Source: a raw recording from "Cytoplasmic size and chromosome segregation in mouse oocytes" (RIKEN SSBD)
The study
The authors artificially decrease or enlarge the cytoplasm of mouse oocytes, film controls alongside, and test whether cytoplasmic size affects the acentrosomal spindle and chromosome segregation in meiosis I.

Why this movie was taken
It is one recording of many, collected to compare oocytes of different cytoplasmic size. Whether this oocyte is halved, doubled or a control was not recorded, and the meaning of "L8" is not known. Left panel: confocal fluorescence, a maximum projection of 11 planes 4 µm apart. The archive names no markers: green (EGFP channel) is probably spindle microtubules and magenta (mCherry channel) probably chromosomes, both inferred. Right panel: transmitted light, middle plane only. Field 53 µm, 0.119 µm per pixel; 199 frames about 5.04 min apart, 0 to 998.3 min. The stage at the first frame is not recorded. 23 frames are missing and black. Whole-field jumps are probably the microscope re-centring. Images are smoothed, gamma 0.8, with one fixed contrast per channel; bleaching is uncorrected, and a weak channel may show mostly background. Depth is lost in the projection. The movie was not chosen for its content and may be uneventful.

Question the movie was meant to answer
How do the spindle and chromosomes behave over time in this oocyte, for comparison with oocytes of other cytoplasmic sizes?

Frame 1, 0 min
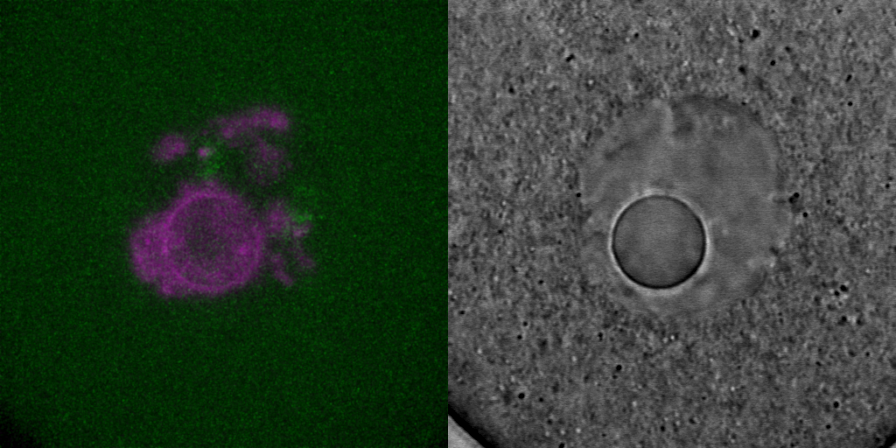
This is a mouse oocyte entering, or about to enter, meiosis I. Its large nucleus, the germinal vesicle, holds 20 paired homologues (bivalents) and a compact nucleolus. Known work shows that CDK1 activation condenses the chromosomes and dissolves the nuclear envelope. Lacking centrioles, the oocyte then gathers microtubules from many acentriolar organising centres and around chromatin, sorts them into a bipolar spindle, aligns the bivalents, and separates homologues into egg and polar body. The experiment asks whether cytoplasmic volume, which sets the supply of spindle components and the dilution of nuclear factors, alters spindle assembly and segregation fidelity.

Here the oocyte is still at the germinal vesicle stage: a clear nuclear area about 25 µm wide excludes the granular cytoplasm and contains an intact, roughly 11 µm nucleolus. The presumed chromosome marker rims the nucleolus, as in the "surrounded nucleolus" state of fully grown, competent oocytes, with further chromatin clumps and strands elsewhere in the nucleus. No spindle exists. Two faint patches of the presumed microtubule marker are probably organising centres at the nuclear surface, though the projection hides their depth. The nuclear outline is uneven but still keeps cytoplasmic granules out, so the envelope is probably intact; how close breakdown is cannot be read from this frame.

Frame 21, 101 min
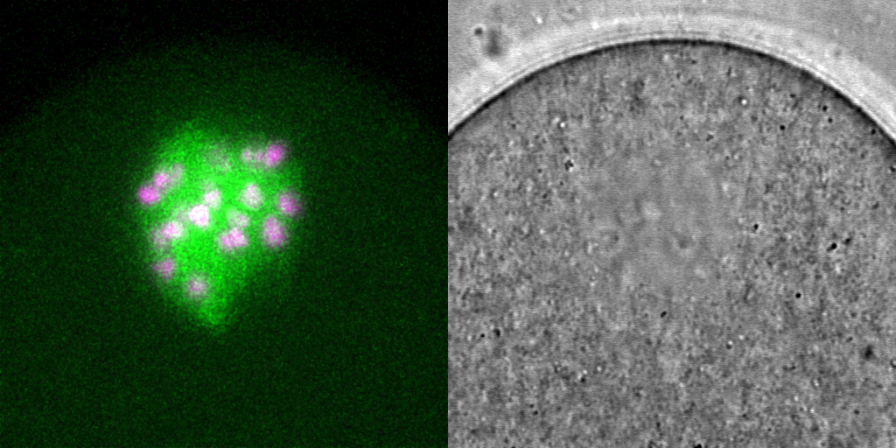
The oocyte enters meiosis I and builds a microtubule mass around its chromosomes, which already begin to leave the cell centre; this is not yet a clearly bipolar spindle. The germinal vesicle keeps its clear area to 35 min, when the nucleolus has shrunk from about 11 to 9 µm while its chromatin rim sharpens and strands thin out, consistent with rising CDK1 activity dismantling the nucleolus and condensing chromatin. By 40 min the nuclear boundary has dissolved, a nucleolar remnant only about 3 µm wide is left and the chromosomes gather into a compact cluster, so the envelope breaks down between 35 and 40 min.

By 66 min the presumed microtubule marker accumulates around the clustered chromosomes. Probably, tubulin and assembly factors now reach chromatin, where Ran-GTP and organising centres promote polymerisation. By 101 min the mass is much brighter, about 19 by 24 µm, and compact bivalents are scattered across it, many near its edge. One tapered end may be an early pole, but nothing is aligned: this is prometaphase I.

The chromosomes lie roughly 4–6 µm from the centre of the oocyte's outline at 66 min but about 15 µm from it at 101 min, and their gap to the nearest cortex falls from about 31 to 20 µm. The outline keeps a radius of about 35–38 µm, so real migration is more likely than a change of focal plane. In other mouse oocytes actin nucleated by formin-2 moves the spindle off centre (PMC6959240); actin is not labelled here.

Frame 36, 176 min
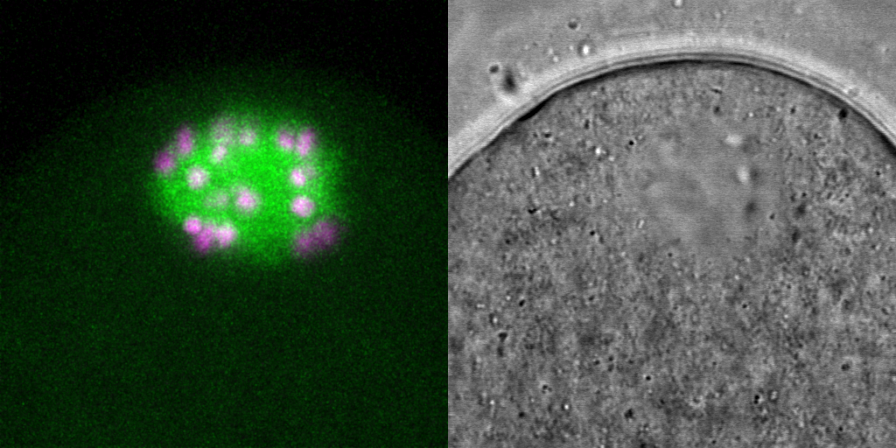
The oocyte stays in prometaphase I, remodelling its spindle without yet fixing a clear axis or aligning its bivalents. The tapered end I suggested as an early pole is blunt by 141 min, so it was not a stable pole. The presumed microtubule mass lengthens to roughly 30 by 15 µm by 151 min, then looks shorter and rounder, about 22 by 18 µm at 176 min. Either an early bipolar axis relaxed or, equally plausibly, an elongated spindle tilted out of the imaging plane.

The bivalents keep shuffling and increasingly sit around the edge, leaving much of the interior clear at 176 min. In other mouse oocytes, early microtubules push chromosomes to the spindle surface, forming a belt before stable kinetochore attachment; this is probably related, though projection cannot separate belt from shell.

The whole group of bivalents also moves closer to the cortex. Its gap holds at about 20 µm until roughly 136 min, then falls to about 15 µm by 176 min, while its distance from the oocyte's estimated centre rises from about 14 to 20 µm. Because the bivalents as a group make this shift, migration explains it better than a change in the mass's orientation, although the outline is seen only in part and its centre is uncertain by a few micrometres.

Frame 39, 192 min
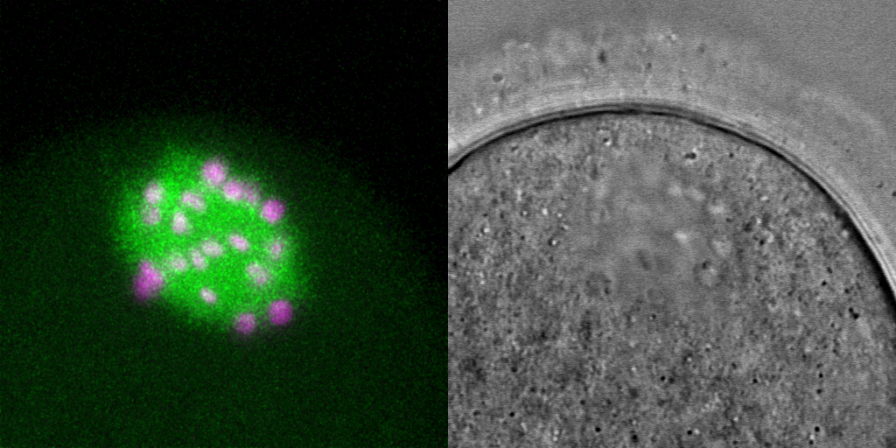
The oocyte remains in prometaphase I: its presumed microtubule mass is turning or reshaping, while the bivalents keep redistributing without congressing. The mass goes from broad at 176 min to about 25 by 19 µm, its long axis now tilted, with most of the reorientation between 182 and 192 min. The oocyte also shifts in the field, so some of this could be whole-cell rotation. The spindle stays about 15 µm from the nearest visible cortex, giving no support for continued migration.

Bivalents now overlie the interior that looked clear at 176 min, so that clearing was transient or viewpoint-dependent, weakening my belt reading. Several of these interior bivalents look elongated, many roughly along the mass's long axis. Early kinetochore pulling or lateral sliding along microtubules could probably do this, but biorientation is unproven. At least two bivalents stay at one edge throughout, barely overlapping microtubules, probably still poorly attached. No metaphase plate has formed.

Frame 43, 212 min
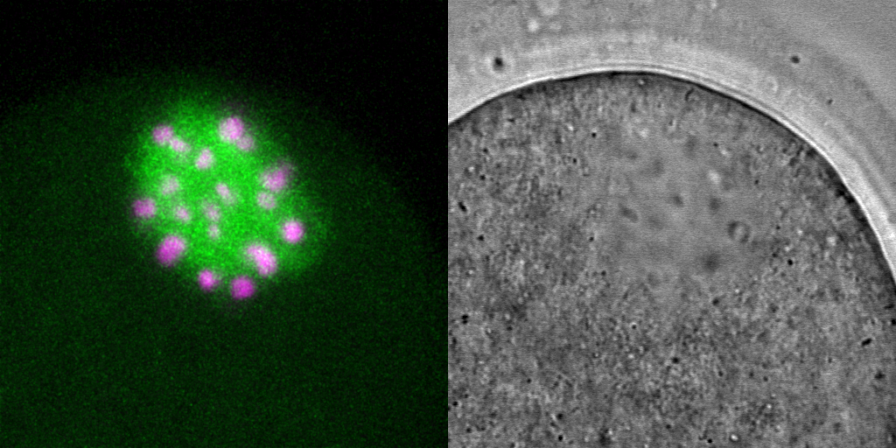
The oocyte is still in prometaphase I, with a microtubule mass that fluctuates without settling on a stable bipolar axis. The mass rounds to about 20–22 µm across by 197–202 min, then lengthens again to about 26 by 19 µm. Its end nearest the cortex tapers at 207 min but is blunt by 212 min, so this is again no lasting pole. Competing microtubule sliding and incomplete pole focusing could probably cause this, though tumbling in depth would look similar. The spindle keeps roughly the same distance from the cortex.

The bivalents again concentrate at the edge while several interior ones remain, spread over nearly the whole length rather than gathering at an equator. One streak about 5 µm long at the edge at 207 min is replaced by two rounder bodies, so it was either a briefly stretched bivalent or two neighbours overlapping. Of the two bivalents lingering off the edge, one still does; the other may have moved inward by 212 min, possibly through new microtubule contacts, but its identity is uncertain.

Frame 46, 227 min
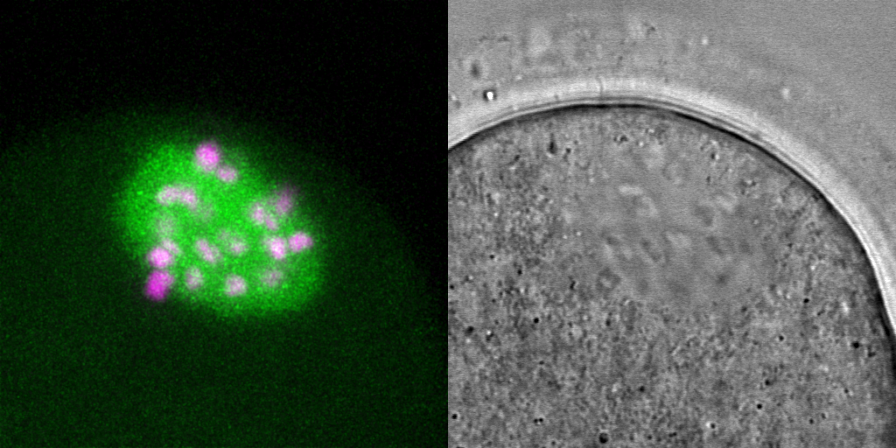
The oocyte is still in prometaphase I, but its spindle axis is now holding better than before. The presumed microtubule mass stays elongated throughout, at about 27 by 18 µm by 227 min, with the axis turning only modestly. From 222 min, microtubule-rich zones almost free of bivalents lie beyond the chromosomes at both blunt ends. Over the interval, the bivalents' full spread along this axis narrows from roughly 22 to 19 µm. This suggests emerging bipolarity, probably as microtubule sorting moves minus ends outward while chromosome-arm forces and early kinetochore contacts draw bivalents inward. Tilt in depth could mimic part of this, and earlier axes did not last.

The bivalents are not aligned: they form a broad scatter rather than a plate. Those at the deep edge at 212 min give way to bivalents overlying microtubules by 227 min, probably because the mass extends past them, while a bright one remains outside at a flank. The spindle lies about 14 µm from the cortex and roughly 20 µm from the oocyte's estimated centre, within about 1 µm of where it was at 212 min, so it is already well off centre and moves little further here.

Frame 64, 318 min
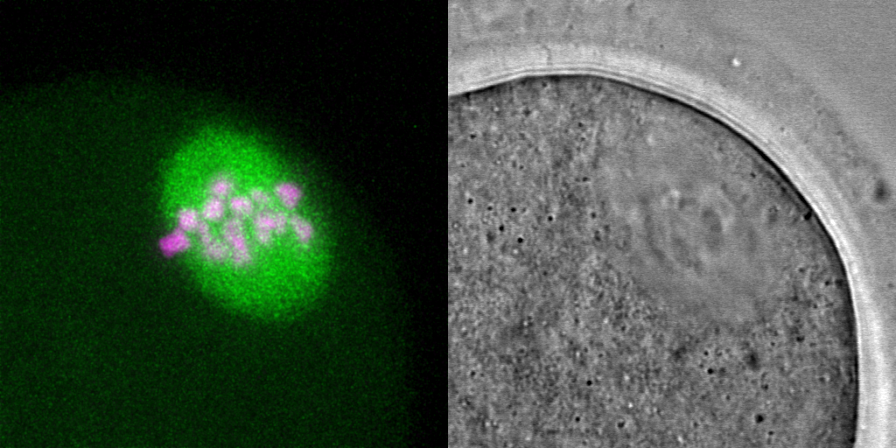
The oocyte has established a lasting bipolar axis and is congressing its bivalents, moving through late prometaphase I. The presumed spindle stays barrel-shaped, about 26 by 17 µm with blunt ends. Although its axis swings around 257 min, microtubule-rich zones free of bivalents persist on both sides from 272 min, which supports the tentative bipolarity of my last note. The axis has thus held from about 3.1–3.5 hours after nuclear breakdown, a usual pace: other mouse oocytes reach a stable bipolar spindle at 3.4 ± 1.3 hours after several attempts (PMC7253481).

Most gathering happens between 242 and 287 min: two bivalents still lie toward one pole at 257 min but not at 272 min. By 287 min the bivalents form an equatorial band roughly 10 µm deep, which persists without tightening further. Balanced kinetochore pulling and chromokinesin forces on the arms probably do this. The elongated body along the axis at 287 min could be a bivalent under tension, or neighbours overlapping.

A bright bivalent still protrudes from the interior-facing flank, level with the band but barely overlapping microtubules, so its attachment is uncertain. The off-centre spindle lies roughly parallel to the cortex and only about 1–2 µm closer to it, so migration has slowed. No homologues have separated.

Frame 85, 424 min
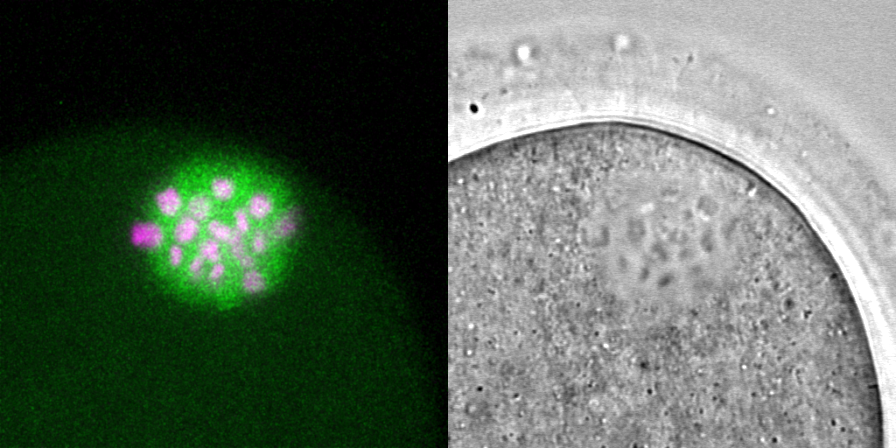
The oocyte has probably turned its spindle nearly end-on rather than lost its alignment, so we now look down the axis onto the chromosome plate. Between 333 and 353 min, the elongated spindle becomes a disc, about 19 µm across at 424 min, while the bipolar poles free of bivalents disappear and the band opens into well-separated bivalents spread over roughly 17 µm. From 373 min, many bivalents are sharp together in the single transmitted-light plane, which favours a shallow plate over a collapsed spindle with scattered chromosomes. The movie cannot say whether the spindle turned within the cytoplasm or the whole oocyte rolled.

The bivalents shift modestly but keep this spread, consistent with late prometaphase or metaphase; in this view, off-plate bivalents could hide in depth. One bright bivalent still sits at the plate's rim, barely overlapping microtubules, so its attachment remains doubtful. The spindle centre stays about 11–12 µm from the cortex, giving no clear migration, and no homologue separation is evident, though separation along the optical axis would be hard to see.

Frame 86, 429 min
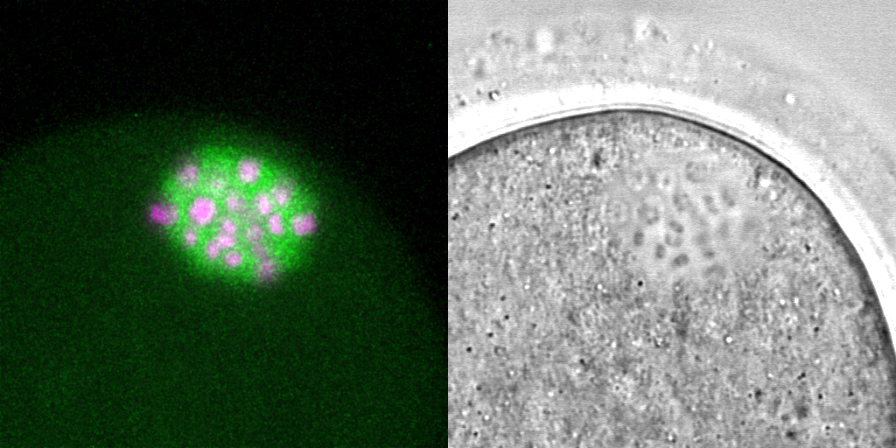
The oocyte is holding its bivalents in a stable, end-on plate: they keep nearly the same arrangement while the whole group turns only a few degrees. The group and the cortex both shift by about 2–3 µm, so most of that displacement is whole-cell movement or re-centring. The spindle, already well off centre, stays about 10–11 µm from the cortex. Such steady neighbour relations, unlike the early prometaphase shuffling, suggest that most bivalents are held by kinetochore and chromosome-arm forces.

Many bivalents remain sharp together in one transmitted-light plane, which supports a shallow plate. Several look lobed or ring-like, compatible with homologues still joined by chiasmata, though this view cannot prove it. The microtubule disc becomes slightly oval, about 19 by 16 µm, probably through a small tilt. The bright rim bivalent remains barely within the microtubules, so its attachment is still doubtful, and no anaphase is visible.

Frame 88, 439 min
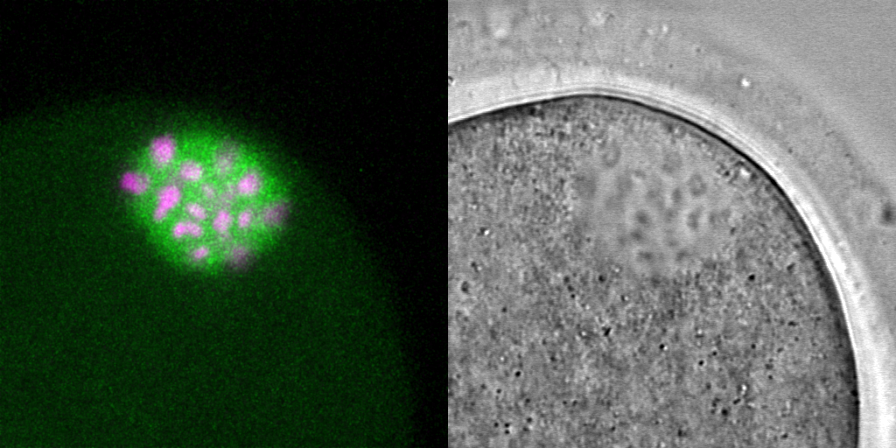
The oocyte keeps its bivalents in the same end-on arrangement, with no sign of anaphase. Most neighbours are recognisable from frame to frame and still spread over about 17–18 µm, so the plate remains late prometaphase or metaphase. There is some local movement: a small bivalent approaches a larger one near the interior-side rim, their centres closing from roughly 3.4 to 2 µm. Uneven kinetochore pulling or oscillation could probably do this, but one sliding over the other in depth would look alike.

Rim bivalents on one side brighten while several opposite dim, and the plate blurs in transmitted light. This suggests it has tilted or left that plane, rather than lost chromosomes. The bright rim bivalent now shows one lobe outside the microtubules and another overlapping them, either one bivalent or two neighbours, so its attachment stays uncertain.

Most of the displacement is shared with the cortex; any approach to it is under about 1 µm, too small to count as migration.

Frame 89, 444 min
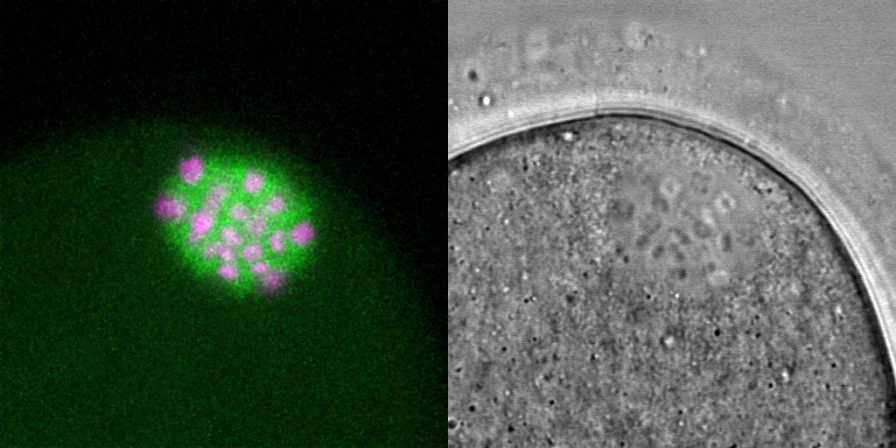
The oocyte is holding its end-on plate without starting anaphase. The bivalents keep recognisable neighbours and a spread of about 16–17 µm, although the group moves about 4–5 µm in the field. The cortex makes nearly the same displacement, leaving the spindle centre about 10–11 µm from it, so this is whole-cell movement or re-centring, not spindle migration.

Rim bivalents that had faded brighten again, others dim, and many are sharp once more in the single transmitted-light plane. This supports my reading that the earlier dimming was tilt or a depth shift, with no loss of chromosomes. A body newly distinct near the interior-side rim has probably also become resolvable this way. The two bivalents that had drawn together stay roughly 2 µm apart, so their approach has not continued.

The doubtful rim bivalent remains two-lobed and partly outside the microtubules, but others around the rim now protrude too. Its position alone is therefore weaker evidence of poor attachment than I implied, as peripheral plate bivalents could look like this.

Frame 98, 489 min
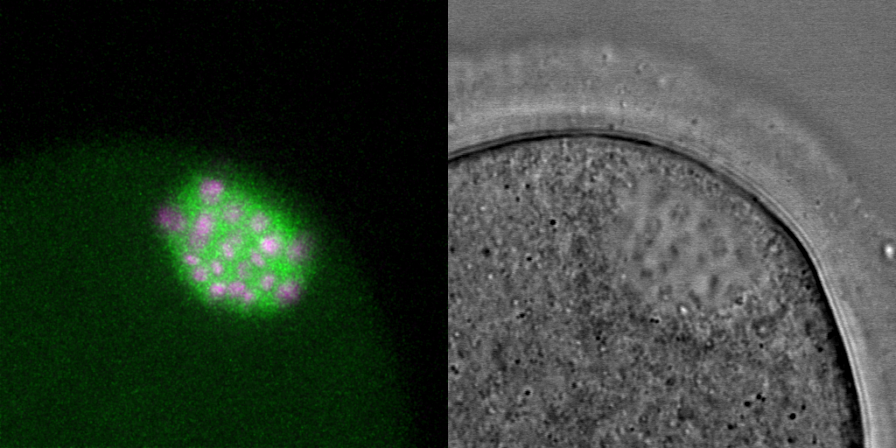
The oocyte is still in late prometaphase or metaphase I, with its bivalents held in a nearly end-on plate and no sign of anaphase. At 459 min the pattern looks rearranged and several bivalents appear elongated, but by 464–489 min much of the earlier arrangement is recognisable again, over about the same 17 µm. A brief tilt, with small movements of individual bivalents, probably explains this better than loss of alignment.

The doubtful rim bivalent overlaps microtubules at 459 min, then protrudes again by 484 min alongside another rim bivalent. Viewing angle therefore probably affects its apparent exclusion, and its attachment cannot be judged.

The spindle, which left the cell centre hours ago, lies roughly 10 µm from the cortex, at most about 1 µm nearer than before. Breakdown was about 7.5 hours ago. In other mouse oocytes the checkpoint protein Mad1 leaves kinetochores between about 3 and 7 hours, up to anaphase (PMC5665484), and three other oocytes recorded for this study separate their homologues about 7 hours after breakdown, so this oocyte is now slightly late.

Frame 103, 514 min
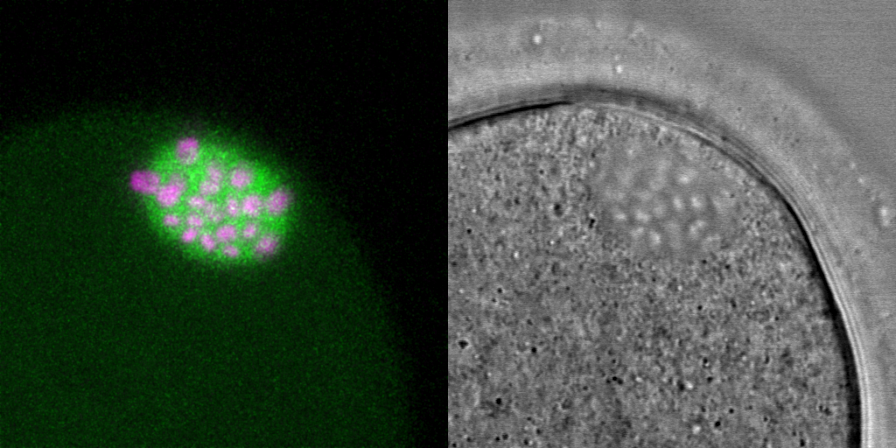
The oocyte is still holding its bivalents in a nearly end-on plate, in late prometaphase or metaphase I, with no visible homologue separation. Their outer arrangement stays recognisable over about 16–17 µm. Roughly 19–20 bodies can be distinguished at 514 min, compatible with 20 intact bivalents, although pairs separating in depth could overlap in this view. Small regroupings do occur: bodies clustered at the interior-side rim at 494 min are better resolved by 504 min, through local kinetochore-driven movement or a slight tilt.

The doubtful rim bivalent brightens by 504 min and protrudes almost clear of the microtubules. As bivalents also switch from dark to bright in transmitted light, a depth or focus shift probably explains the brightening rather than further condensation, and attachment remains unresolved.

The spindle lies about 9 µm from the cortex, which makes most of the same displacement. Any further approach is about 1 µm, and the change of focus could account for it. If the checkpoint is still restraining APC/C, as is likely, this frame cannot show whether unattached kinetochores are the reason.

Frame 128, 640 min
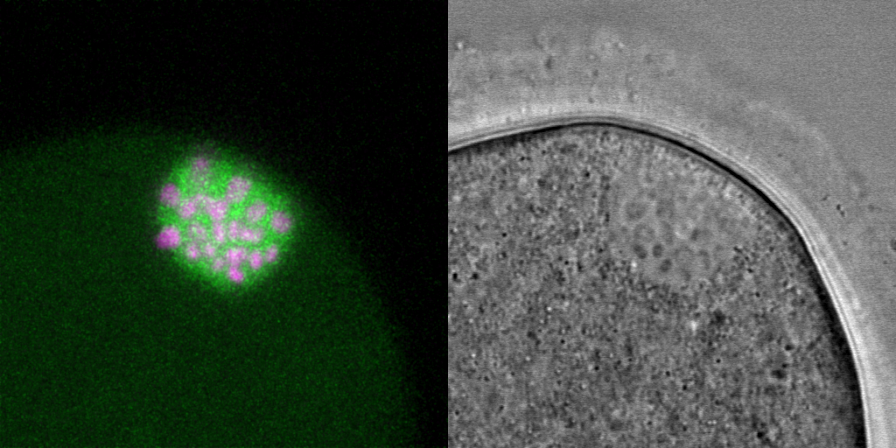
The oocyte is still held in late prometaphase or metaphase I, keeping its bivalents in a nearly end-on plate with no visible homologue separation or polar body. The presumed spindle rounds from an oval of about 19 by 15 µm to a disc about 17 µm across, and the bivalents keep a spread of roughly 15–16 µm. Those on the cortex-facing side fade around 575 min and are distinct again by 600 min, so a passing tilt probably explains this better than lost alignment.

Some bivalents look rod-like around 620 min and rounder or ring-like by 640 min, probably still chiasma-linked homologues seen at changing angles. The former bright rim bivalent dims by 534 min while another rim body brightens; I cannot tell whether it moved or a different bivalent took its place.

The spindle stays about 9 µm from the cortex, so it makes no further approach. Ten hours after breakdown, anaphase is about three hours overdue compared with three other oocytes from this study. In those, the presumed microtubule signal roughly doubles as the spindle narrows after anaphase; no such brightening occurs here, so a separation merely hidden in depth is unlikely. Persistent checkpoint signalling is one likely cause of the delay.

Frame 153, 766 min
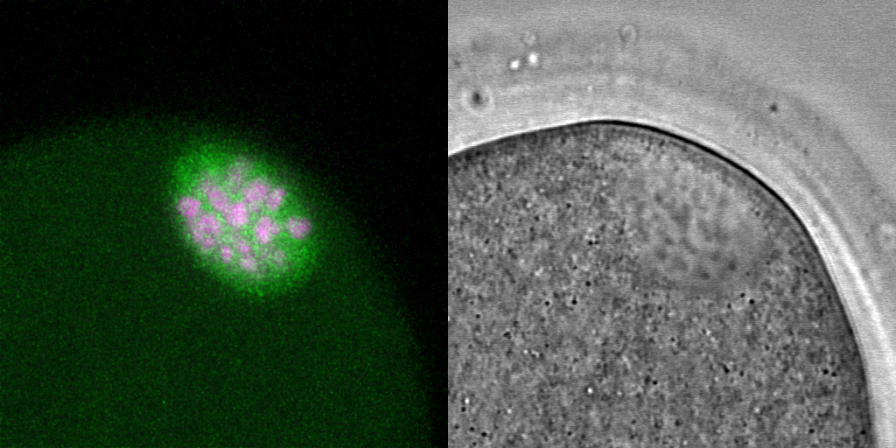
The oocyte is still in late prometaphase or metaphase I, with no visible homologue separation or polar body about 12 hours after nuclear breakdown. This delay makes sustained checkpoint activity more likely, though weak APC/C activation, unstable attachments or stress from culture, imaging or manipulation could also hold it here.

The spindle probably rocks between end-on and oblique views. Microtubules extend beyond the bivalents on opposite sides at 681 min, the bivalents nearly fill the spindle again at 726 min, and zones almost free of bivalents return at 746–766 min. By 766 min the spindle measures roughly 22 by 15 µm and its bivalents span about 13–14 µm. This fits a foreshortened bipolar spindle, although real elongation cannot be excluded. In these oblique views the bivalents still form a single group, with no sign of two sets moving apart.

A bright bivalent protrudes from the interior-side rim at 640 and 726 min but not at 766 min, again suggesting that apparent exclusion depends on viewing angle. The spindle centre stays about 9 µm from the cortex, as at 640 min, so it makes no further approach.

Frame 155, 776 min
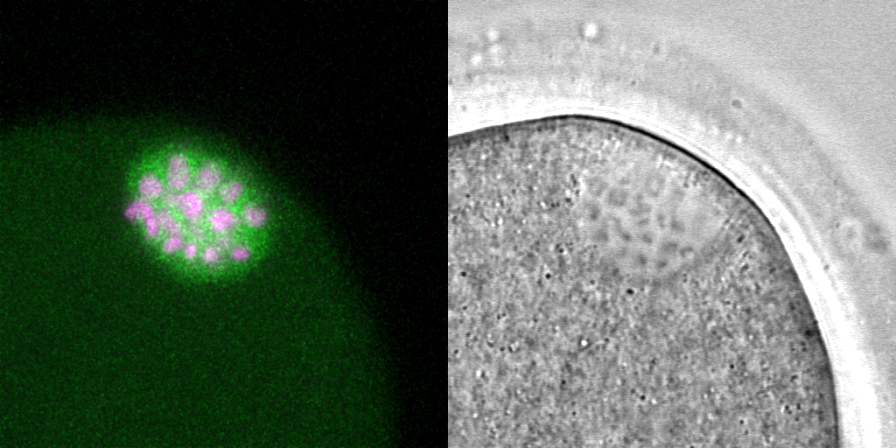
The oocyte is still in late prometaphase or metaphase I, and its spindle is swinging back toward an end-on view, with no sign of anaphase. The zones almost free of bivalents at opposite ends of the spindle narrow between 766 and 776 min. The presumed spindle shortens to roughly 19–20 by 15–16 µm while the bivalents open slightly to span about 15 µm. Because recognisable neighbours keep their order as this happens, tilting of a coherent group explains it better than real spindle elongation and collapse, or dispersal of the bivalents.

A body barely visible near one end at 766 min becomes distinct at the interior-side rim by 771 min, and a bivalent on the opposite flank protrudes again, probably both through the same tilt. About 15–16 bodies can be distinguished, so some of the expected 20 must overlap.

The cortex makes most of the spindle's displacement, and the gap between them stays at about 9 µm.

